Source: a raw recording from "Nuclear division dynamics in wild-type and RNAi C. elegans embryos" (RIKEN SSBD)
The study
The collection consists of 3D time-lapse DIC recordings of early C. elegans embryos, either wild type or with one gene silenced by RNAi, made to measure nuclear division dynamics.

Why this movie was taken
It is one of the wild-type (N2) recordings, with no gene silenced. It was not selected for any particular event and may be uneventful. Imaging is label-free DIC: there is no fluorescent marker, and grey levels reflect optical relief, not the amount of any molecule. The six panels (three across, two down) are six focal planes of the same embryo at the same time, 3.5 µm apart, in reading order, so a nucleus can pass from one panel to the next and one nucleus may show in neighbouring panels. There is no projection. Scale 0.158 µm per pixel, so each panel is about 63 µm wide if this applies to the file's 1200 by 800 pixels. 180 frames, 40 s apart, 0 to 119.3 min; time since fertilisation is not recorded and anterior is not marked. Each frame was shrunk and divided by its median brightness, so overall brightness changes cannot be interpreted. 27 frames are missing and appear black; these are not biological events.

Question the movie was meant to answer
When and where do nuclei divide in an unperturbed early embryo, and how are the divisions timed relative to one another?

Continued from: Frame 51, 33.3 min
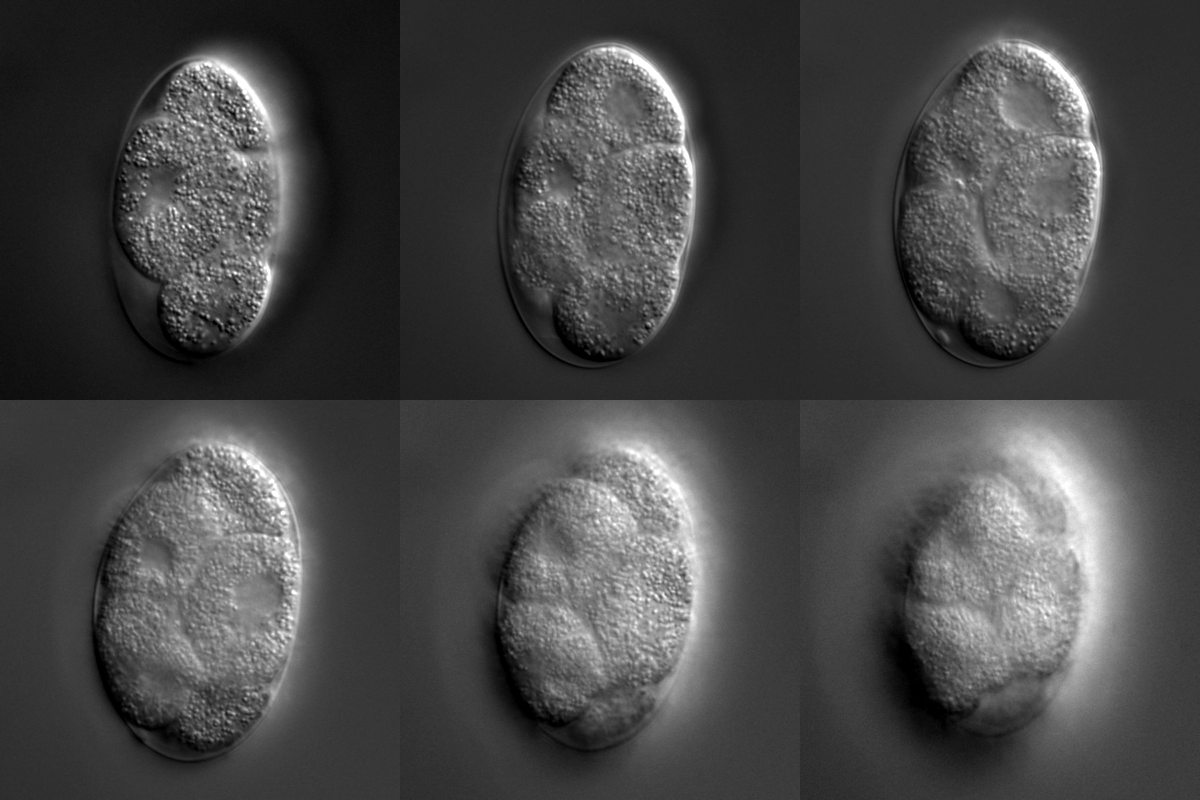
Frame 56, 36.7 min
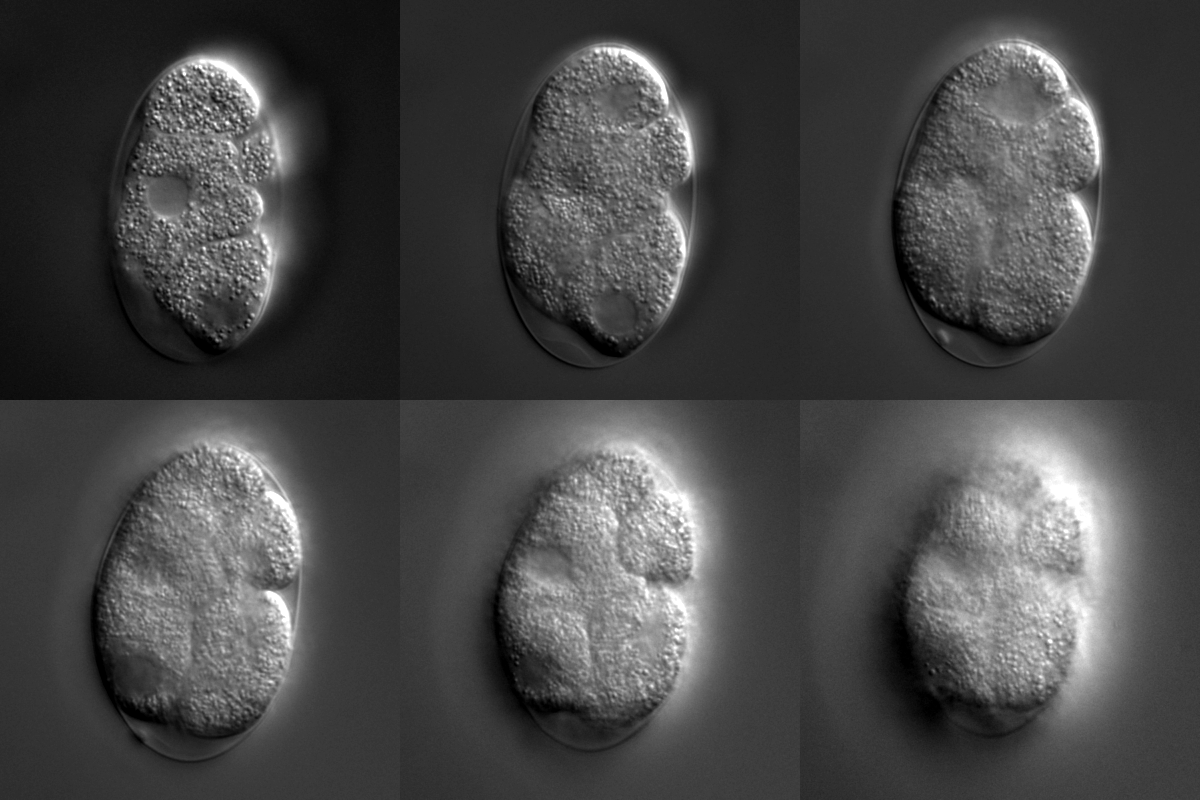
EMS is now dividing along the embryo's long axis into a posterior E and an anterior MS, about 3 min after the AB daughters' late cytokinesis. EMS's nuclear area loses its round form by 34.7 min, and by 36.0 min a furrow indents its ventral surface. The notch deepens through several planes by 36.7 min. In a deeper plane E already looks rounded and outlined, but full separation from MS is not established. In known embryos, Wnt and Src signals from P2 help set this spindle axis and E's gut fate; the orientation here fits that.

All four AB granddaughters now have nuclear areas at separate positions and depths, so their cytokinesis is probably complete. ABpl's and ABal's nuclei become crisp and round, while the deep ABar and ABpr nuclei are blurrier.

P2 keeps a distinct nucleus through 36.0 min; its outline is broader and less regular at 36.7 min, so it is probably entering mitosis last. The order is AB daughters, then EMS, then P2.

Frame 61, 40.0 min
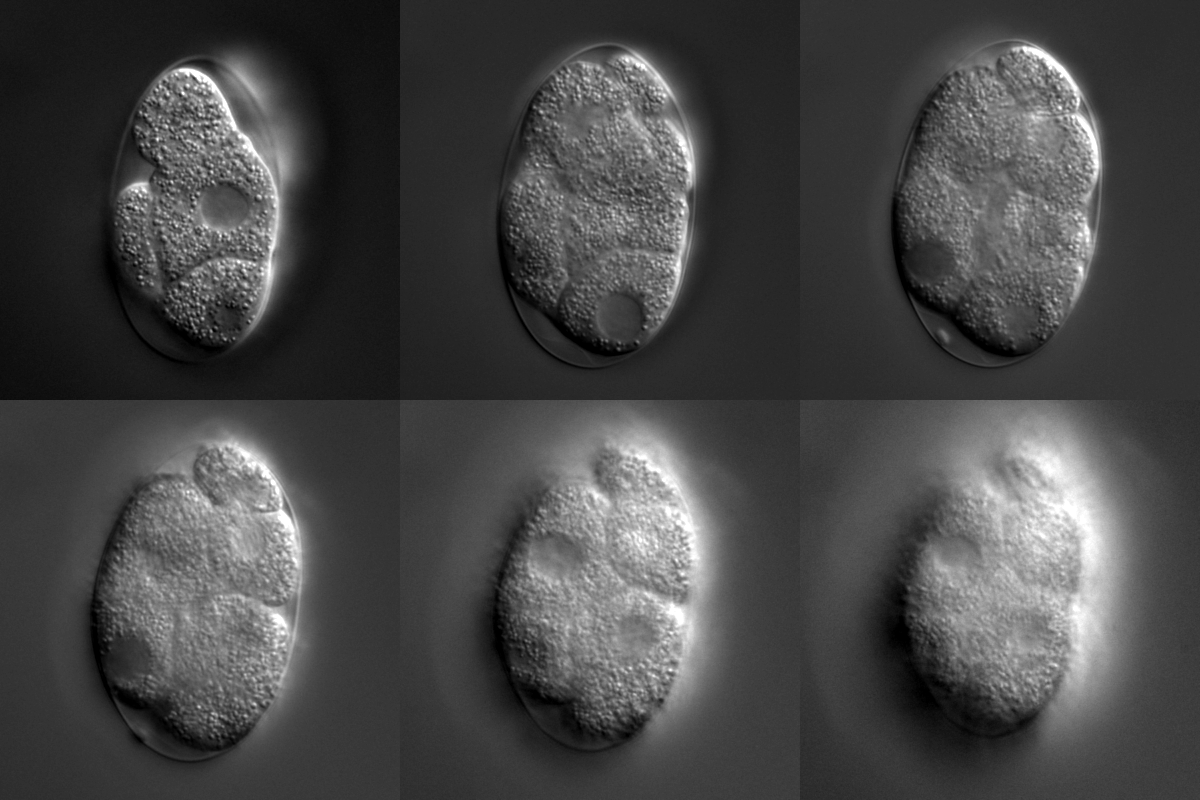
P2 has divided, completing the expected set of eight cells. Its clear zone stretches across the posterior end at 38.0–38.7 min, and a furrow cuts in by 39.3 min, about 3.3 min after EMS's furrow. The smaller ventral daughter, touching E, is probably P3, the germline precursor; the larger dorsal one is C. Their sizes fit another PAR-polarised division. E and MS are now separated by a clear boundary, and their nuclei are reforming.

Meanwhile ABpl moves across the presumed left side. Its nucleus travels about 9 µm ventrally, fastest at the end, while ABal's and ABpr's barely shift, arguing against whole-embryo rolling. E's shallow portion disappears from this plane, and a dorsal cell, probably ABar, becomes exposed there as its nucleus rises about one plane. In other embryos, ABpl migrates using actin-rich protrusions during chiral morphogenesis, building left–right asymmetry. That may be acting here, although pushing by dividing P2 could contribute; no protrusion is resolved.

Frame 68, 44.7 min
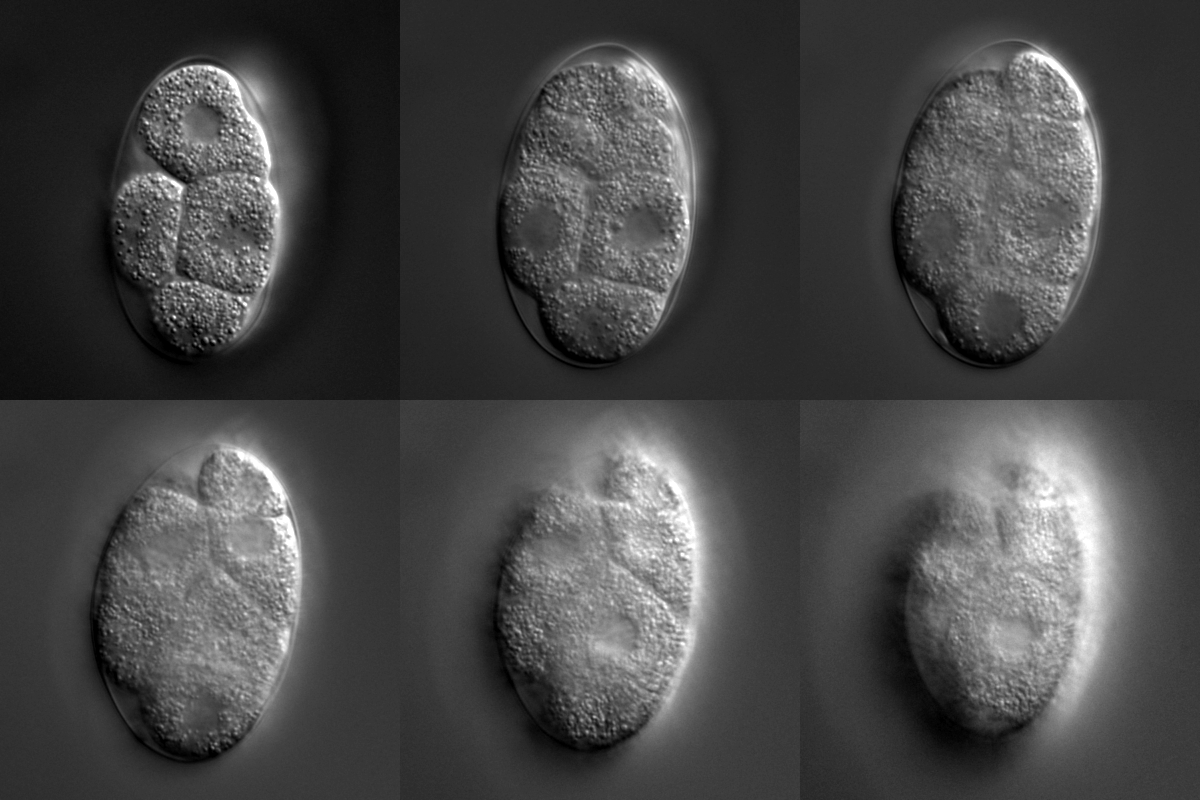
The embryo is in an eight-cell interphase: P2's daughters rebuild nuclei while the older cells rearrange, and no new furrow appears. C's small, irregular clear area at 40.7 min becomes a round nucleus by 42.7 min and keeps enlarging. E's and MS's nuclei also become clearer, consistent with continued nuclear regrowth.

The AB cells shift gradually at different depths. The nuclei of ABpl and ABal sink about one plane while that of dorsal ABar rises by about the same amount; ABpl's also moves about 4 µm ventrally and anteriorly, and deep MS's moves dorsally. Together these motions resemble a turn about the long axis. P3 and E shift little, favouring twisting among cells, perhaps with a partial roll, over rigid rolling of the whole embryo. ABpl's earlier migration may therefore include some of this turn. Cortical flows or protrusive migration could drive it, but neither is resolved.

ABpl, ABar and ABal also meet along straighter, sharper boundaries, probably as adhesion widens contacts during interphase.

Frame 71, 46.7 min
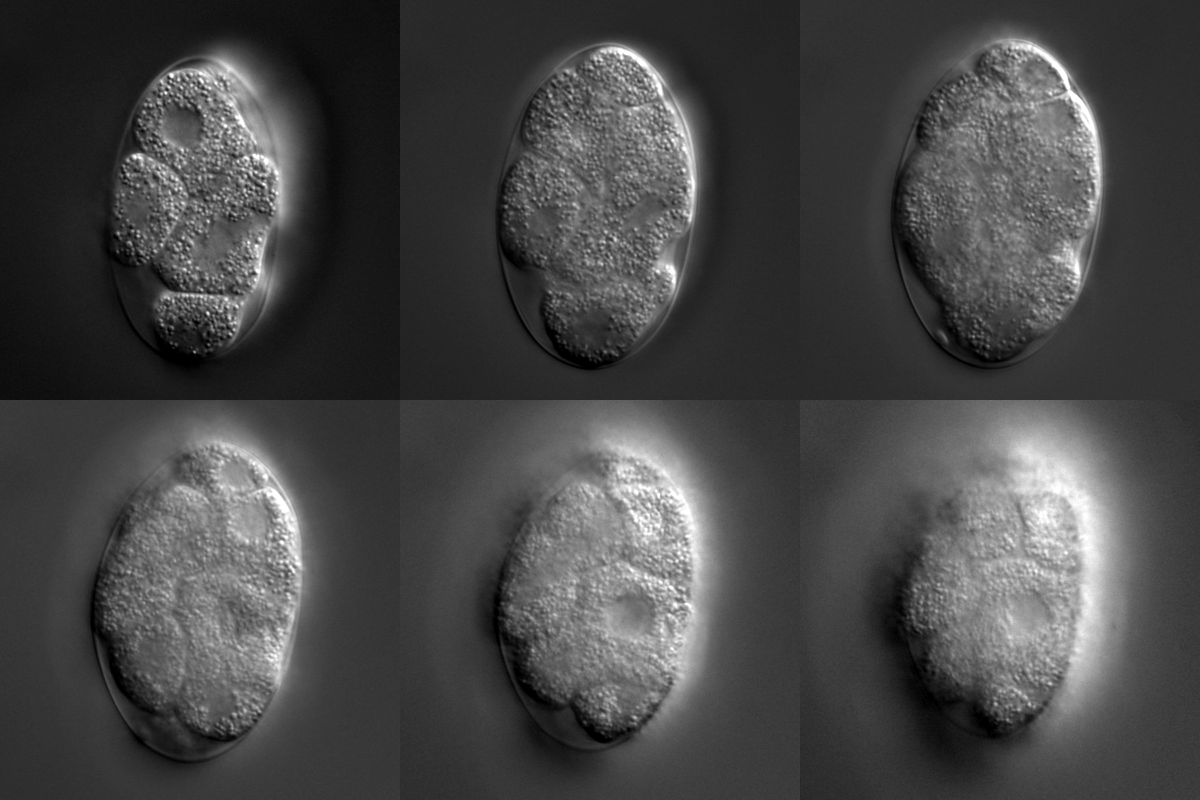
All four AB granddaughters appear to be dividing as one group, while C, E, MS and P3 keep intact nuclei. ABpl's nucleus is already irregular at 45.3 min; by 46.7 min the cell has lengthened obliquely along the anterior–posterior axis and a notch cuts its ventral side, so it is in late anaphase or early cytokinesis. ABar and ABal lose their round nuclei, and rounded cell bodies appear deeper, suggesting divisions partly along the viewing axis. ABpr shows a broad clear area, but its stage is least certain.

This wave comes about 13 min after the previous AB division, similar to the preceding AB interval. Known faster AB cycles, linked to inherited PLK-1 and CDC-25 enrichment, fit this order.

E and MS nuclei shift about 3 µm posteriorly and P3 spreads across the posterior pole, while anterior gaps widen. Elongating AB cells probably push these neighbours within the shell; mitotic rounding could also open the gaps.

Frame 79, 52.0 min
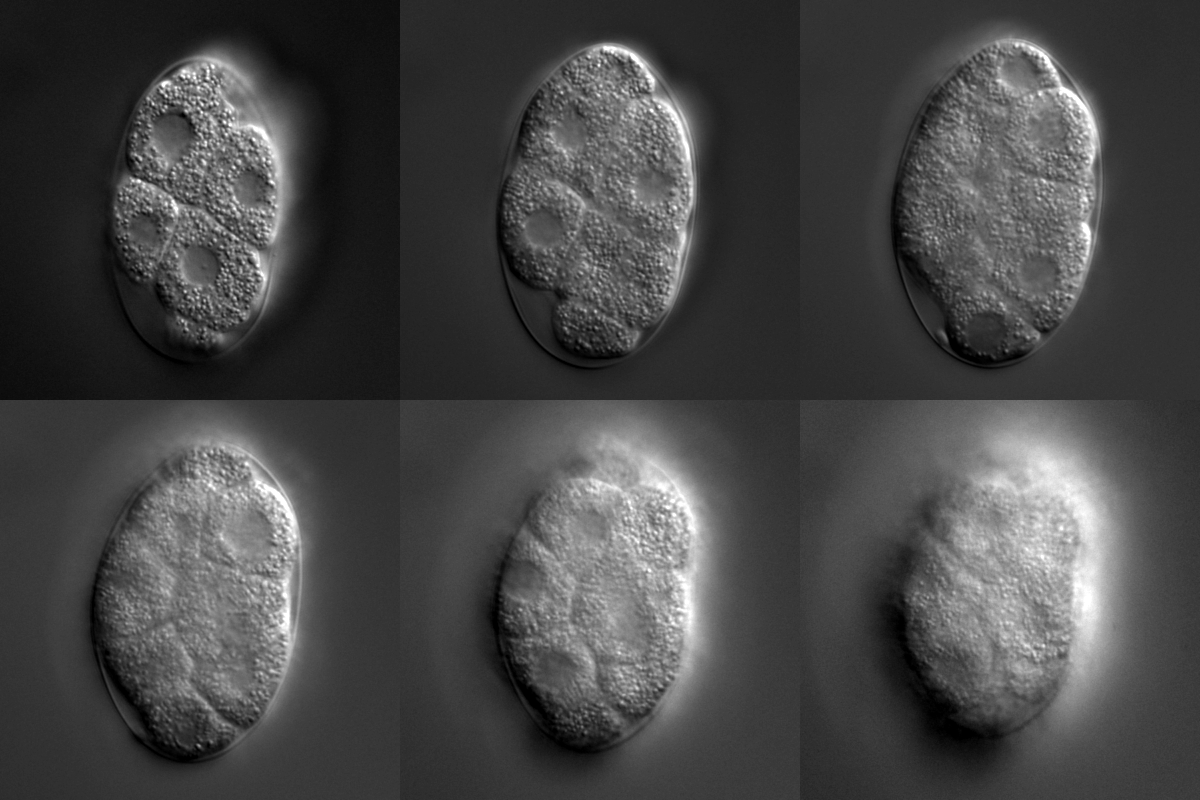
The AB lineage has completed its synchronous round, giving a twelve-cell embryo: eight AB cells plus MS, E, C and P3. New boundaries are clear by 48.7 min, and nuclei then reform and enlarge. By 52.0 min twelve separate nuclear areas can be followed through the planes, so ABpr, whose stage was uncertain, has probably divided with its sisters. ABpl's daughters lie on the shallow side, while ABal's anterior daughters now have nuclei deeper down.

The embryo also rearranges during this interphase. The anterior cell nearest the viewer, probably from ABal, steadily withdraws from the shallowest plane as ABpl's anterior daughter extends toward it, and a dorsal ABar daughter's nucleus rises. Crowding and changing adhesion could drive this; protrusions are not resolved.

MS is probably next into mitosis: its large round nucleus, sharp at 50.0 min, becomes a broad, elongated clear zone by 52.0 min. E, C and P3 keep round nuclei, fitting their slower cycles.

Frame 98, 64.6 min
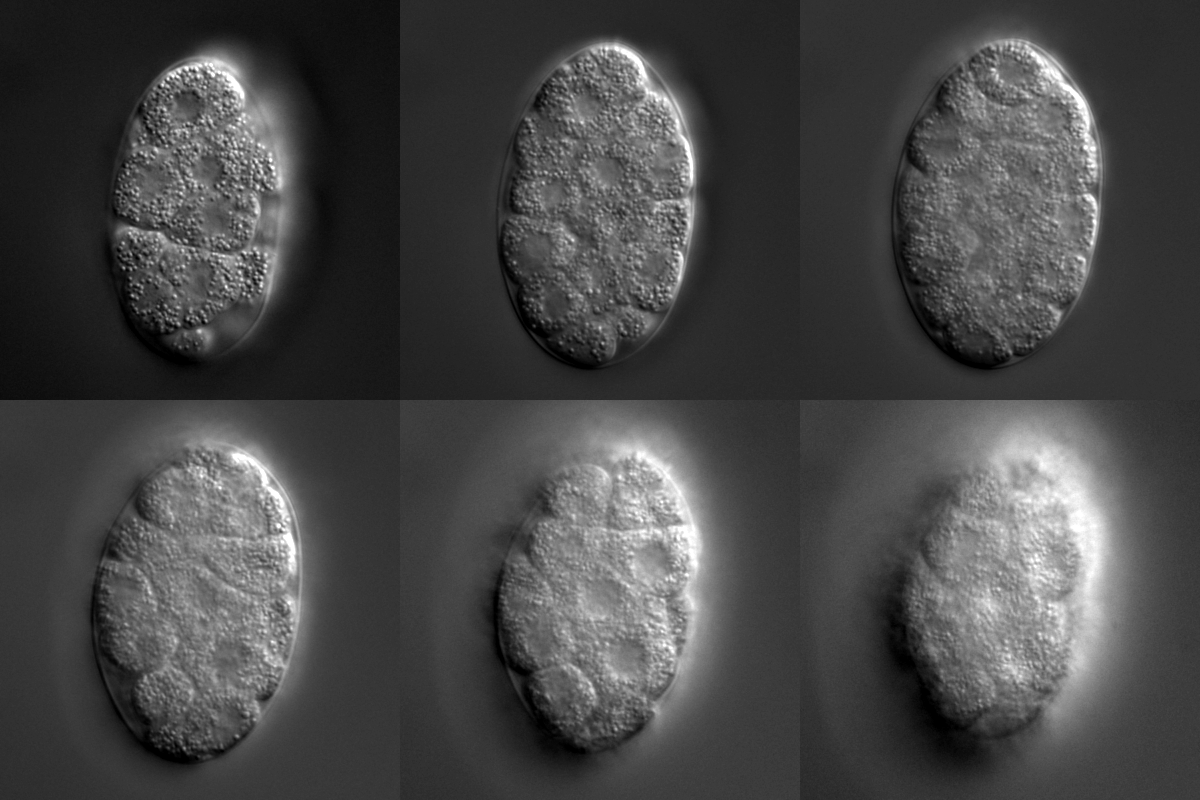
The embryo has passed through several staggered divisions, ending with the AB lineage's next synchronous round. MS goes first: its elongated clear zone gives a deep ventral furrow by 53.3 min. E follows, losing its round nucleus around 53.3–54.7 min, and two E-daughter nuclei lie at the posterior-ventral surface by 56.0 min. C rounds up with a large nucleus, shows a long spindle zone at 57.3–58.0 min, and is waisted by 58.7 min, about 19 min after P2's furrow.

ABpl's anterior daughter and the dorsal ABar daughter still hold large round nuclei at 60.0 min, lose them by about 62 min, and have been replaced by smaller cells by 63.3–64.6 min. This AB round therefore comes about 15–16 min after the last. P3's large clear nucleus also gives way to a much smaller one between 63.3 and 64.6 min, so P3 has probably divided with this wave, giving the germline P4 and its sister D. That would make 24 cells, although not every cell can be traced.

The smaller cells now fill the anterior-dorsal gap, which shrinks from roughly 50 to 20 µm² in the shallow plane, and meet along straight, taut boundaries, probably through adhesion and crowding. Gastrulation is not evident.

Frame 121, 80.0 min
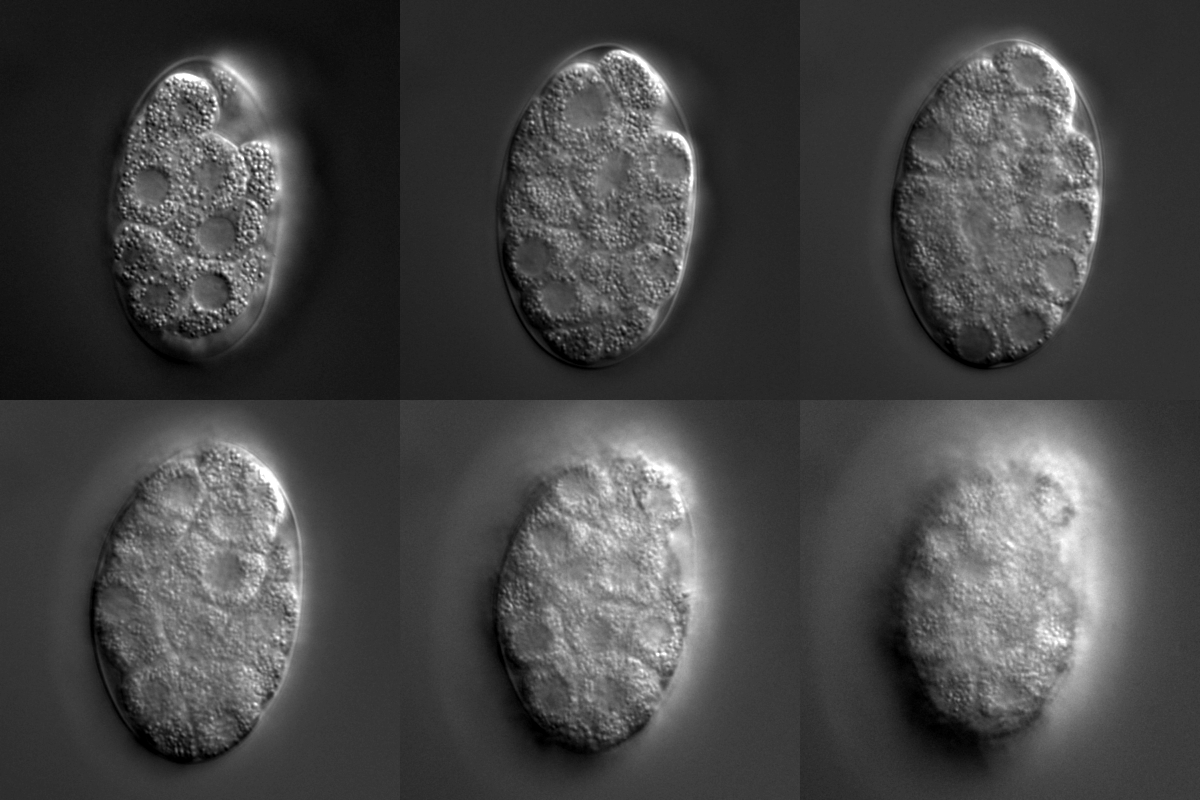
The embryo begins to gastrulate: the two E daughters, Ea and Ep, the gut precursors, move inward from the ventral surface while the AB-derived cells sit in a long interphase. Ea's large round nucleus, followed from E's division, lies about 8 µm from the ventral surface at 64.6 min and about 13 µm from it by 80.0 min, and it moves about one plane shallower. Over the same time the nucleus of a nearby ventral surface cell stays put, so the whole embryo is not simply rolling, and from about 73 min another cell's nucleus lies between Ea and the shell. Ep's nucleus moves inward less. In other embryos Ea and Ep ingress from the 26-cell stage, pulled in by contractile apical actomyosin [PMC3583717]; no myosin is visible here.

The deep MS daughters probably divide just as this starts: their nuclei are lost by 72.7 min, about 20 min after MS divided, and new notches appear by 73.3–74.6 min.

The shallow AB nuclei keep nearly the same positions from about 67 min, growing crisper without a furrow. At least 15 min have passed since the last AB round, so the AB cycle is lengthening, as known for these smaller cells.

A gap at the posterior-ventral shell grows from about 30 to 60 µm² in the shallow plane, beside the ingressing cells, and may reflect their inward pull.

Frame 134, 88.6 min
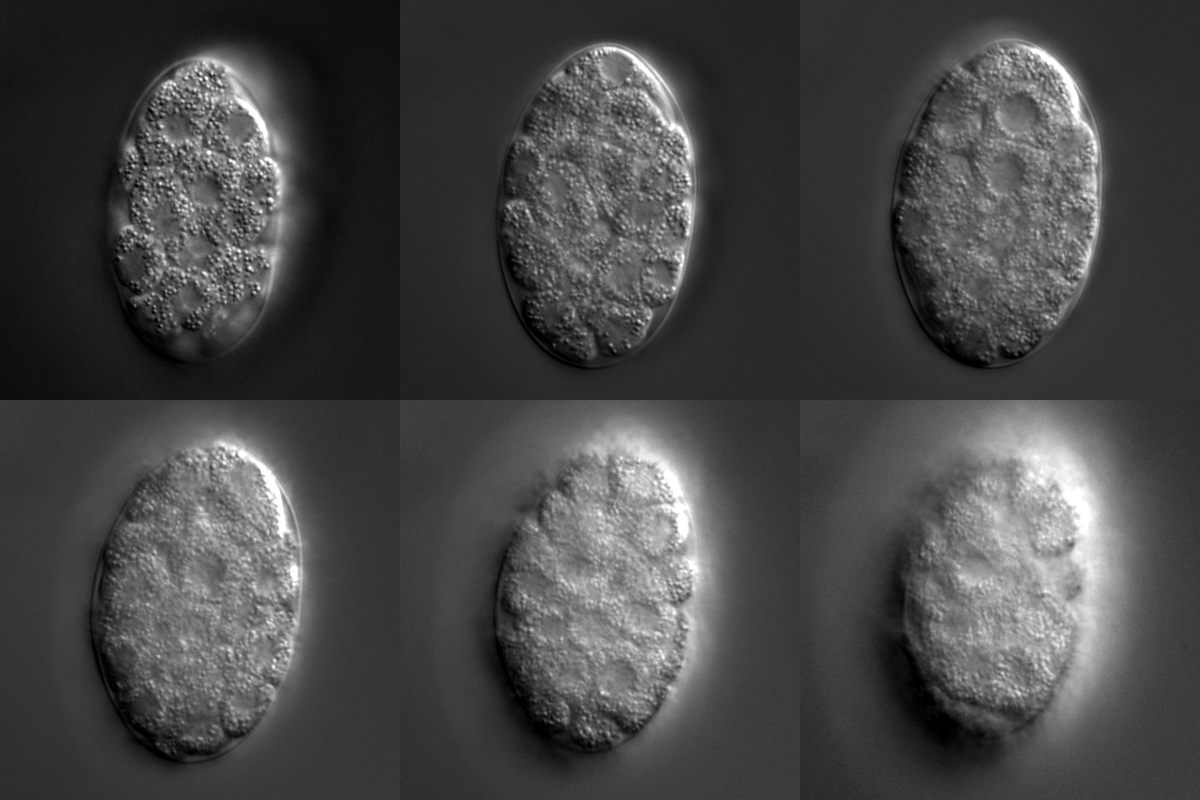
Divisions resume by lineage: C's daughters divide first at the posterior, and the AB cells follow several minutes later. The two posterior cells traced to C lose their nuclei by 80.7–81.3 min, about 23 min after C divided, and smaller daughters are present by 82.7 min. Large, sharp nuclei persist in the AB-derived cells of the middle and anterior regions until about 86.0 min. Most of these are gone or shrunken by 87.3 min, and at 88.6 min smaller cells with small nuclei and new notches occupy the region, suggesting recent mitotic exit. This is probably the 16-to-32 AB round. It comes about 24 min after the last, against 13–16 min before, supporting the suspected lengthening of the AB cycle.

Ea and Ep do not join in. Their two large round nuclei are conspicuous beneath the posterior surface cells, and by 88.6 min lie about 16 and 12 µm from the ventral surface, Ea near the embryo's core, with surface cells between them and the shell. They are therefore probably internalised. Their long interphase fits the known extended Ea/Ep cycle of about 42 min [PMC4152275].

The posterior-ventral gap closes from about 70 to 20 µm² between 82.0 and 84.6 min as new C-derived cells fill it, while the gap at the anterior pole widens, probably from division-driven rearrangement.

